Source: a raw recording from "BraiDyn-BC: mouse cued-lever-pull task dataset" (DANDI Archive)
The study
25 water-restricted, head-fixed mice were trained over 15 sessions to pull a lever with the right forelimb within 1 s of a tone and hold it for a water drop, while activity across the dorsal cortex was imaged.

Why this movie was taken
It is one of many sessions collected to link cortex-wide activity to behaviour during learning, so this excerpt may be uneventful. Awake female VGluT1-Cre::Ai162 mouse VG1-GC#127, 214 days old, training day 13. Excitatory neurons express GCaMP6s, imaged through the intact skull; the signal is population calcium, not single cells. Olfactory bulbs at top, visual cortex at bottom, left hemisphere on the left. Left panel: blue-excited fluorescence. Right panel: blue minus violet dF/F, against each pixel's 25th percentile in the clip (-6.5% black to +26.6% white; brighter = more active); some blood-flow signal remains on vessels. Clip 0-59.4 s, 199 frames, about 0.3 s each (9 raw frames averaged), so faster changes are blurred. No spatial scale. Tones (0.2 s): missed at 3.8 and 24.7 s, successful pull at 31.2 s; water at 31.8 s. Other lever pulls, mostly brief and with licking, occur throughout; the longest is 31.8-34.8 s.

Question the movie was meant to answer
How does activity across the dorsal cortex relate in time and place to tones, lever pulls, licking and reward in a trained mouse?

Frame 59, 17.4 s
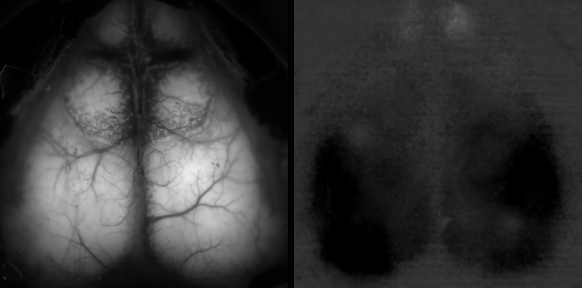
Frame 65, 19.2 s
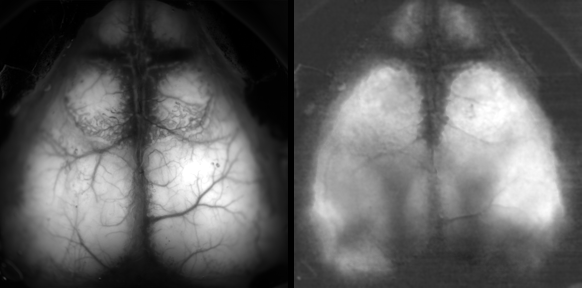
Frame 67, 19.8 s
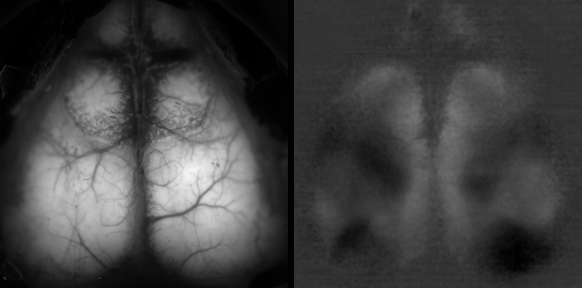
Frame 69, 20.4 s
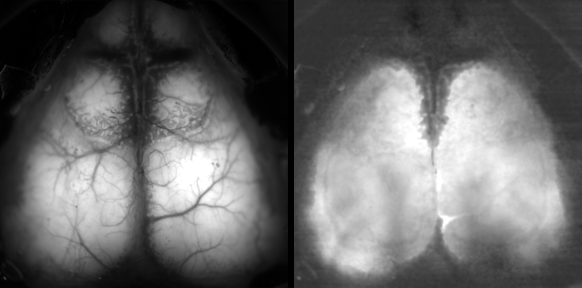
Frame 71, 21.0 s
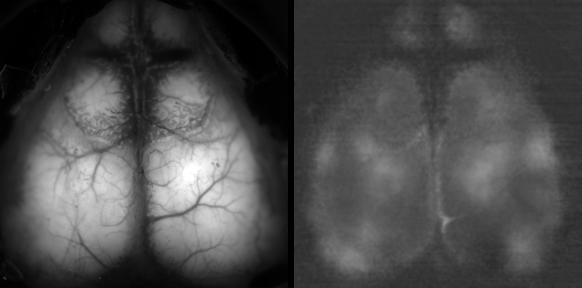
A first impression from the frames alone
A medial, hourglass-shaped network is active about half a second before two self-initiated pulls, then spreads outward. Seen: at 19.8 s and 44.1 s nearly the same pattern appears. Paired strips from medial frontal to retrosplenial cortex are weakly active, while the limb areas and right visual cortex are low. A pull is recorded at 20.4 s and 44.6 s, and activity has become widespread by then. The strips flank a dark sinus, so they are unlikely to be the sinus blood signal. Inference: this could be a preparatory or arousal state before an uncued action, with medial cortex leading lateral cortex. The rewarded pull shows no clear version of it in the frames shown. The case at 19.8 s follows a volley, so some of it may be leftover calcium, and a strip episode at 17.7 s had only a momentary lever movement.

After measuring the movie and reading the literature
Limb cortex quiets before pulls, exposing midline strips
Before most unprompted lever pulls in this mouse the limb areas of the cortex are quiet, which makes two midline strips stand out, but the strips are usually not raised themselves and add nothing measurable to predicting the pull.

The main test comes first, because it went against the finding. If a medial network prepares the pull, raised strips should predict action better than quiet limb cortex alone. They do not: among low-limb frames in the main movie, 8 of 16 with both strips up come within 1 s before a pull or lick bout, and 24 of 52 without (p=0.49). Across three sessions of this mouse it is 17/35 against 68/149 (p=0.47); adding mouse #85, 24/43 against 79/197 (p=0.068).

The picture itself is real. At 19.8 and 44.1 s, paired medial frontal (M2) and retrosplenial (RSC) strips are 3-6% above baseline while limb areas are slightly below it; the maps correlate at 0.76. Off-midline peaks and matching blue-only values exclude sinus blood and the violet correction. Unequal decay after the 19.2 s volley argues against residual calcium alone. The shape recurs around other pulls, and once with no pull for 2.3 s.

What precedes pulls consistently is low limb signal: below its mean before 16 of 16 isolated uncued pulls, while the strips are above theirs before 4 of 16. Strip-minus-limb contrast exceeds circular shifts in this mouse's three sessions and in #85, but not in #48 or resting #87, so in 2 of 4 mice, with few pulls outside this one.

Even the limb drop needs caution. The mean includes pulls, when limb is bright. Against other quiet frames the drop is -4.5% with p=0.073, and not significant in the other sessions; contrast survives matching for time since the last pull only in the main movie (p=0.026). Ordinary quiet between bouts may suffice. Strict hourglass frames do exceed chance before bouts (21 of 53 against 8.8, p=0.005), but so do low-limb frames without raised strips (87 of 312 against 47.1).

No outward spread is seen: areas rise in the same 0.3 s bin, and strip and lateral signals correlate best at zero lag in 6 of 6 movies. Nine-frame averaging hides faster order, and the percentile baseline affects which areas look active.

Seen: the strips, their recurrence, low limb signal before pulls. Untested: cause, arousal, and earlier face or paw movement, which the source paper reports before the lever in its example session. The nearest opened paper, Mitelut et al., already describes a negative phase before self-initiated pulls, with limb cortex most informative. What is left is a new appearance of a known kind of state, mainly in one mouse.

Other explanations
1. Distinct medial preparatory network (about 10%). For: strict frames fall before bouts more than chance (main 7/14 against 3.0, p=0.021; pooled 21/53 against 8.8, p=0.005), at all 12 cut-offs tried. Against: low-limb frames without strips up are also enriched (87 of 312 against 47.1, p=0.005); strips add nothing in this mouse; RSC is not raised against quiet time in any movie; only 5 of 16 main-movie bouts preceded; 32 of 53 frames fall outside the window. With #85 added, 24/43 against 79/197 (p=0.068), so a small effect is open.
2. Earlier face, paw or posture movement, or arousal (not excluded, may coexist). No video or pupil here; load sensor only as 2 s means. Source reports forepaws and nose moving before the lever. Lick contact starts about 0.1-0.6 s before 3/16 main pulls, but 7/11 and 5/6 in this mouse's other sessions.
3. Blood signal: about 3%; off-midline peaks, present in blue alone. The sinus brightens with pulls and may add to frames within them.
4. Residual calcium after the 19.2 s volley: partial at most at 19.8 s, no such volley just before 44.1 s.
5. Processing: the 25th-percentile baseline sets which areas look 'active' in absolute terms, so it can shape the picture, but not the timing of contrast. Averaging 9 raw frames hides order below 0.3 s, so a fast outward sequence is untestable. The excerpt is 60 s of a 30 min session.

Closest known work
Nearest: PMC9671502 (Mitelut 2022, opened at passages). Same: widefield, self-initiated lever pulls, negative phase before pulls, limb cortex most informative, retrosplenial also tested. Differs: seconds-long, 15 s lockout, decoding. Left as new: only the paired-strip appearance of that state in this dataset.
PMC12871110 (preprint, opened at passages): parietal-retrosplenial motif 10 preferentially active 1 s before forepaw movement in wild type; no limb suppression in passages read.
PMC10120783 (preprint, opened at passages): M2 and widespread ramp around self-initiated locomotion; mostly connectivity.
PMC12307678 (source, opened).
PMC13313688 (opened at passages): RSC first to discriminate context after a whisker stimulus; cued.
PMC8285666 (opened at passages): orofacial suppression before delayed licking; cued.
PMC7332290 (opened at passages): midline and barrel activation on rewarded go trials; cued.

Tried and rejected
Rejected: sinus leak, violet-subtraction artefact, duplicated or saturated frames, residual calcium as sole cause, an outward wave at 0.3 s resolution. Could not be run: cued against uncued (0-4 isolated cued pulls per movie), face, paw and pupil timing, raw frame rate, whole sessions. ROIs moved by translation only (mean-image r 0.925-0.998), less exact in other mice. The strict cut-offs were set after seeing the main movie; 12 variants agree. Many tests, no multiple-comparison correction. Withdrawn: M2 raised before pulls in day 11 and #85 (frame-permutation p=0.002, 0.001) becomes p=0.12 and 0.047, and 0.27 and 0.44 after time matching. A check failed on a library argument; rerun as a check.

